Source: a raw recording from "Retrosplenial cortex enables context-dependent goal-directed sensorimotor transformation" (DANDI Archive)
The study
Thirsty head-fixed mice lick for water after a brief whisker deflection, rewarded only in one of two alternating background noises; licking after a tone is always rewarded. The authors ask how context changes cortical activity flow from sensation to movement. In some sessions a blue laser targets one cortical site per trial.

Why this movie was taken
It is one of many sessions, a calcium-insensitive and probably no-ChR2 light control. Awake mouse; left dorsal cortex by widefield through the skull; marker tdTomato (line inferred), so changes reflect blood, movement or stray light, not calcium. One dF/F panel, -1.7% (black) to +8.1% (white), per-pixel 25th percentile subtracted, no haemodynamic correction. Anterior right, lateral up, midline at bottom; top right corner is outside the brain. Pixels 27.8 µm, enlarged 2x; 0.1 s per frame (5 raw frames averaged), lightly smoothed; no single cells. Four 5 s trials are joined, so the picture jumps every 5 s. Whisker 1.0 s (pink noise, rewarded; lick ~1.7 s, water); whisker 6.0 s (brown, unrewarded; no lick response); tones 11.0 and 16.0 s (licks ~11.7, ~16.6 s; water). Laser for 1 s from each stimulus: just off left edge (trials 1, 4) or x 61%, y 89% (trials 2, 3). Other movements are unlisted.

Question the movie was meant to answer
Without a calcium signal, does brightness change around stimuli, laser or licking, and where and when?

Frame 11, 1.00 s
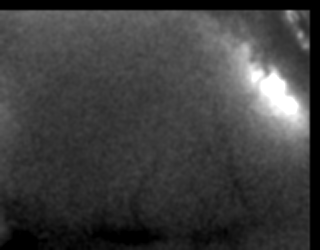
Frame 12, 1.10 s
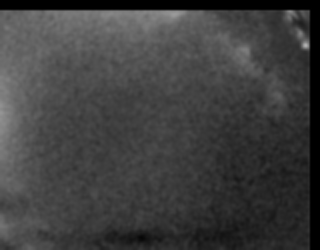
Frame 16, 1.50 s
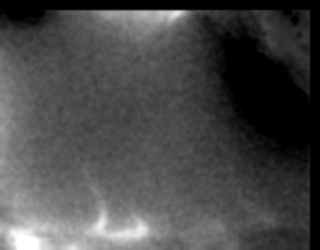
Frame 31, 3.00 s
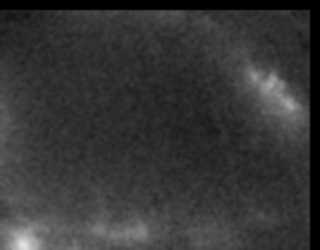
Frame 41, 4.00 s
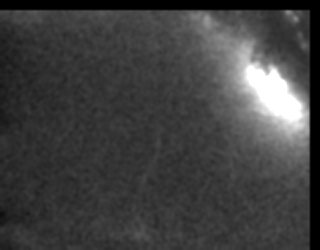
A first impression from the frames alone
Fast brightness drop after every stimulus, about half a second before licking, in calcium-insensitive cortex. Seen: the saturated margin falls to a faint glow or below baseline within about 0.2 s of both whisker deflections and both tones. The midline and pial vessels brighten at the same time or within about 0.1 s. Established: tdTomato does not follow calcium, and neurovascular coupling is slower than this. Inference: a startle, orienting or lick-preparation movement shifts the brain before the first lick at about 0.7 s. The signal has the latency expected of sensory-evoked or premotor calcium activity, over frontal cortex where such activity matters to the study. Other sessions of this mouse, described in the notes, link it more to starting a response than to touch or light.

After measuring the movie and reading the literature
Non-calcium brightness jump that probably marks movement onset
In a mouse whose brain marker should not report nerve activity, the cortical edge darkened and midline vessels brightened 0.1–0.2 s after all four touches and sounds in this clip, probably because the animal began to move before its tongue reached the spout.

Movement was not measured here: no face or jaw trace and no raw frames were supplied, so the cause below is inferred. The brightness change itself is seen.

At 4 of 4 stimulus onsets, two whisker deflections and two tones, the bright anterolateral margin collapses. It barely changes in the first 0.1 s and completes 62-79% of its drop by 0.1-0.2 s, while the midline sinus and joining vessels brighten. The maps are nearly identical (r 0.93-0.98), and no other window in the clip matches.

Touch and tone giving one map, with no focal response in whisker cortex, argues against sensory activity. Specks outside the brain change as bright-dark stripes at all four onsets, above the quiet maximum in 3 of 4 within 0.1 s. Cortical calcium or blood cannot easily do that; movement can. Before one tone this change had already begun. Against this, one of two hits in 16214287 shows the cortical map without a corner change.

Is it tied to responding? Cleanly testable hits have it 5 of 5, all in mouse PB195; a sixth is cut off by the clip's end. Cleanly testable unanswered trials have it in 1 of 4, and 1 of 2 in PB195. That favours responding over startle but cannot settle it. Trials in 16214365 lie on joins and are not counted. Four copies arise without a stimulus, three in PB195 and one in PB198, so a stimulus is not needed.

The laser accompanies every onset in this movie, but none of 4 tdTomato laser-only trials reaches threshold, though one has a brief sinus rise, and the pattern occurs in a session without laser.

Could processing create it? Joins are 1 s from these onsets. Clipping hides amplitude, and subtracting a percentile shifts zero; neither makes a step. Averaging five raw frames limits timing to 0.1 s. The excerpt of four trials cannot give a population rate.

The listed lick comes at 0.6-0.7 s, but the paper reports jaw opening at 103 +/- 12 ms in rewarded whisker trials. The step therefore probably marks movement onset rather than preparation. How movement alters light is open: vessels brighten mostly as single peaks, so focus, tilt or blood displacement remain alongside shift.

The nearest opened paper, PMC8285666, reports midline and frontal tdTomato signals in a related task, and PMC12119086 names licking as a driver of brain motion. What is left is a small caution about retrosplenial and tongue/jaw positions from about 0.1 s; the paper's 60 ms result is untested here.

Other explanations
1. Startle or orienting movement to the stimulus, whatever the response (about 20%, a subtype within the movement reading): fits the no-lick trial and the very early corner change; sounds can evoke body movement <50 ms (PMC9905016). Against: 3 of 4 cleanly testable unanswered trials lack the full pattern, but only one of those is in PB195. It cannot be excluded.
2. Fast venous or other blood displacement without brain motion (about 10%): fits single-signed vessel brightening; does not by itself explain stripes outside the brain.
3. Slow neurovascular response (<5% for the first 0.2 s): too fast, from established knowledge; may add later.
4. Laser light, heat or opsin (about 2%): all four onsets here also had laser, so this clip alone cannot exclude it. Against: 0 of 4 tdTomato laser-only trials at threshold, 3 spontaneous events in a no-laser session, no local excess at the target (0.62 against ring 0.55; 2.33 against 1.99), while the test finds the jRGECO1a spot (5.11 against 1.09). One laser-only trial did have a brief sinus rise.
5. Stimulus hardware (<2%): same map for coil and tone and without either.
6. Real calcium signal because the marker is mislabelled (about 3%): the raw file says jRGECO1a. Against: no focal wS1 response, no laser photo-activation spot.
7. Processing artefact (about 1%): see full report.

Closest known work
Nearest: PMC8285666 (opened by passages), same laboratory, whisker-to-lick task with tdTomato controls. Same: positive 'intrinsic' signals in midline and frontal tdTomato cortex. Differs: delayed licking, averages, no clear response to the whisker stimulus and no fast margin drop in the passages read.
PMC12119086 (opened): GFP controls show behaviour-locked changes; licking and chewing named among the strongest drivers of brain movement; motion likely explains an initial fast decrease at locomotion onset in some neurons. Differs: treadmill, mainly two-photon.
PMC9905016 (opened by passages): stereotyped sound-evoked body movements, some <50 ms. Differs: spikes, no optical artefact.
PMC13313688 (source, opened): jaw onset and control averages.
PMC9518861, PMC7318612 (search abstracts only): motion artefacts in activity-independent channels.
Left as new: only the single-trial map and its timing near 0.1 s in this task.

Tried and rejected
Laser as cause: target-against-ring test with a positive control, 0 of 4 tdTomato laser-only trials at threshold, a no-laser session. Focal whisker response: none. Stimulus-specific maps: no. Simple sideways brain shift at onset: vessel profiles mostly single peaks (hp max 1.1-1.3, min -0.4 to -0.5 at y 215); a bipolar vessel is visible only later, about 2.8 s.
Withdrawn from my first draft: 16214365 as a clean repeat at a tone and a clean miss (both on joins), and 'every stimulus followed by a lick' as strong evidence. A Fisher test I ran on 7 of 7 against 1 of 5 (p 0.01) is not used because it counted those trials and pooled mice.
Not possible: raw-rate latency, displacement, face alignment, all-trial averages. Searches for movement-driven brain motion or venous signals found no closer case.

